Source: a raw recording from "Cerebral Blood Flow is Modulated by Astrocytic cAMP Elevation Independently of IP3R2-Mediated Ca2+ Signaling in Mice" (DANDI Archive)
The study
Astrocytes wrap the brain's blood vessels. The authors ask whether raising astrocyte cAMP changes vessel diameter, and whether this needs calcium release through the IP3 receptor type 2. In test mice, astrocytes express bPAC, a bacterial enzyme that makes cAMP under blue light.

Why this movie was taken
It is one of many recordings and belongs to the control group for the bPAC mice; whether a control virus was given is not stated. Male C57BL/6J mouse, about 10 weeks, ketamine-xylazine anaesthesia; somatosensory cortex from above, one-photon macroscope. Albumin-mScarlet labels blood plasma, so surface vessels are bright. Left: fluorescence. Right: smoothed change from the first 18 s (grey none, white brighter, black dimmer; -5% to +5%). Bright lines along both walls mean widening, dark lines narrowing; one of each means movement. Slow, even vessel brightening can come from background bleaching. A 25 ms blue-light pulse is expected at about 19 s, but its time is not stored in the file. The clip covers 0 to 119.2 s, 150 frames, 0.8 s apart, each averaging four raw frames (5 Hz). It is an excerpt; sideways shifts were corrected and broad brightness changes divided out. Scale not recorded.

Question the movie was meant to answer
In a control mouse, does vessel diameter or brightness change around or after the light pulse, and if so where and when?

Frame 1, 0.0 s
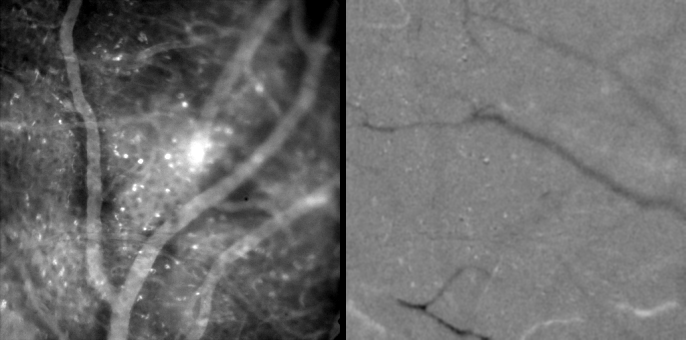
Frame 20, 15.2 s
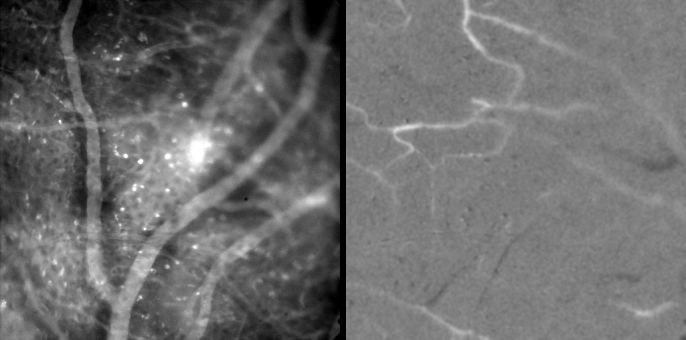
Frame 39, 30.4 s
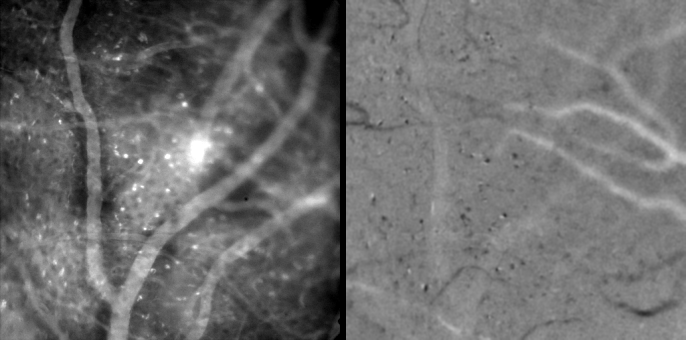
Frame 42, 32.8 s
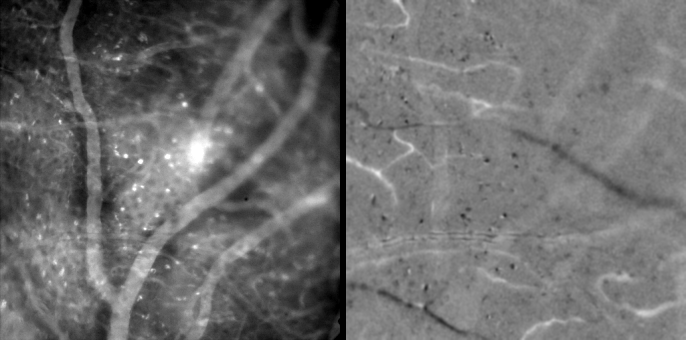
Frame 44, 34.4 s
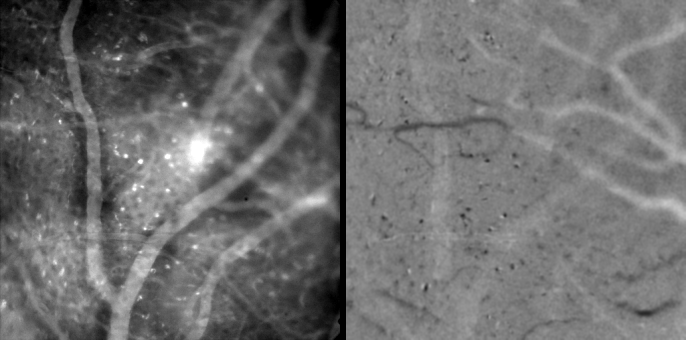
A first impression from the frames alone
Distant slender vessels seem to take opposite phases of one field-wide rhythm of blood content. Seen: set A is often dark while set B is bright (6.4, 32.8, 47.2, 50.4 s; partly at 9.6, 71.2, 83.2 and 104.0 s). At 20.0 and 34.4 s the oblique and parallel networks are bright while the fine feeder and the far lower hook are dark. The hook flips from bright to dark between 32.8 and 34.4 s and between 83.2 and 84.8 s. Exceptions include 15.2, 44.0 and 112-115 s, and the confluence vessel at 20.0 s. Inference: the notes treat the other vessels as having their own timing, but many may share one oscillation, with local phase set by transit delay or by how plasma and red cells are shared at branches. An upstream pressure, breathing or vasomotor rhythm could drive it; aliasing of a faster rhythm is possible at 0.8 s sampling.

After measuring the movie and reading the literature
Thin brain-surface vessels share one slow beat
In one anaesthetised control mouse, 22 of 22 thin vessel segments brighten and dim to one shared beat of about four seconds, with timing that is graded between vessels rather than split into two opposite groups, and neither what drives the beat nor why distant vessels end up opposed is settled.

Two things limit this result. First, the test that would make transit time the reason for opposite phases came out against it: relative to the oblique vessel, a fixed phase offset beats a delay in 6 of 16 regions and loses in 2, with 8 ties; relative to the lower-edge vessel it is 5 to 2 with 9 ties. Second, no breathing, pulse or pressure trace and no 5 Hz frames were available, so the driver is unknown.

What is seen is a shared slow rhythm. All 22 traced segments are coherent with distant segments above surrogates (median 0.82), mostly at 0.21-0.34 Hz, and relative phase holds through the clip. The oblique vessel opposes the set-B mean over all frames (r = -0.63, opposite in 75%). So the reader's observation of opposition is right for those vessels. It does not extend to two field-wide sets: 58 of 161 coherent pairs have intermediate phase, against 31 near opposition. The confluence vessel belongs with the oblique vessel inside the band (0 deg) but is mostly slower.

Phase is graded along 13 of 22 segments. Bright fronts move down the oblique and upper vessels over successive frames, and slow and in-band delays share sign in 13 of 15 segments. Transport of plasma-rich and cell-rich blood is a reasonable inference for these, since albumin labels plasma. It does not cover the other nine segments or the cross-field offsets, for which sharing at branches or different entry timing is needed.

Five other movies were opened. One control mouse shows the rhythm strongly (14 of 17 segments) and looks more two-phased than the main movie; the bPAC mouse shows it weakly (7 of 10, small signal); three do not clearly show it, including another recording of the same mouse (0 of 7).

Could processing make it? Four-frame averaging suppresses 1-4 Hz to 15-25% but not a heartbeat near 5 Hz. Segment delays favour no folding in 11-13 of 15, which is supportive, not decisive. Normalisation spreads the rhythm to quiet tissue at 0.03% only, and tissue motion is under 0.02 px, though its y component is weakly linked. The rhythm precedes the light pulse.

The nearest paper opened is a study of 0.25 Hz entrained vasomotion in awake mouse cortex, nearly in phase across areas. Vessel-specific graded phase under anaesthesia is what remains. The source paper could not be found.

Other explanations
(a) Branch sharing or fixed offset between vessels, the reader's second option. For: constant offset better in 6 of 16 and 5 of 16 regions; two-sided phase distribution in rec_16129988; step at one junction. Against: gradients inside 13 of 22 segments and 58 of 161 pairs at intermediate phase. About 0.4; can coexist with transit.
(b) Aliasing. Averaging four frames passes only 15-25% of signals at 1.0-4.0 Hz, but would pass 94% at 4.75 or 5.25 Hz if exposure is short (computed), so a heartbeat near 5 Hz folded by the 5 Hz camera is not removed by averaging. Against: delays are closer to no folding than to 1.25+f, 2.5+f, 3.75+f and 5+f in 12, 13, 11 and 11 of 15 segments, and 13 of 15 have the sign that reverse folding would invert. Not decisive: offsets reach 105 deg and low-frequency delays are loosely determined. About 0.15.
(c) Motion. On fixed structures with vessels masked: 0.017-0.018 px SD; coherence 0.35 in x (limit 0.38) and 0.53 in y (limit 0.43), so y is weakly but significantly linked. In rec_16129988 x is linked at 0.65 (limit 0.41). Earlier patch values up to 0.89 may be contaminated by vessels. Motion this small cannot give filled brightness fronts, but it fits a breathing-type or pressure driver. About 0.03 as direct cause.
(d) Brightness normalisation. Quiet tissue carries the rhythm (0.89) but at 0.03%; it could add slight opposition, not 0.4-1.3% signals. About 0.02.
(e) Drivers: breathing, blood-pressure waves, vasomotion, self-sustained network oscillation; untested. Absence in the other recording of this mouse (0 of 7) speaks against a constant systemic source unless state or field matters.
(f) Light pulse: rhythm present before 19 s (SD 0.81, later 0.90 and 1.01 for B_botC; 0.51, 0.64, 0.87 for the oblique vessel); amplitude does grow through the clip, cause untested.

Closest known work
Nearest: PMC11023696 (opened in passages): macro-zoom TexasRed plasma imaging of awake mouse cortex, spontaneous vasomotion and visually entrained 0.25 Hz vasomotion, nearly in phase across areas. Same: similar imaging, frequency and field-wide rhythm. Differs: region-mean blood-volume signal, visual drive, near-equal phase. Left as new: vessel-by-vessel, graded and partly opposed phase of a rhythm in thin vessels under anaesthesia.
PMC9270315 (opened in passages): models of oscillation from red-cell splitting at branches; same: haematocrit oscillation; differs: small model network.
PMC6750893 (opened in passages): red cells make flow fluctuate in brain networks; differs: time-averaged, capillaries.
PMC12159494 (opened in passages): travelling blood-volume waves near 0.1 Hz in rats, cites travelling vasomotion along pial arterioles; differs: frequency, method, inflammation.
PMC7758475 (opened in passages): mouse nerve red-cell velocity; assigns 0.15-3 Hz to breathing; differs: single nerve vessels.
PMC10487464 (opened in passages): albumin-mScarlet through thinned skull, arteriole diameter; notes dural vessels visible.
PMC7876320 (search abstract only): slowly moving 0.1 Hz facial blood-volume phase in people.

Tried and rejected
Transit delay as the full explanation of opposite phase: rejected on its own test, reversing my first draft. Two discrete phase groups: rejected in the main movie (58 of 161 pairs intermediate), but not in rec_16129988. Motion and normalisation as direct causes: rejected on size. Spliced or repeated frames: none seen, differences 1.78-2.43 grey levels. Excerpting: the rhythm runs through all thirds, so the choice of excerpt did not create it within the clip; outside it is unknown. Vessel type (dural, pial, arterial, venous) not settled. Dim static bands in two kymographs (35-40 s, 43-48 s) may be brief stalls; not tested.

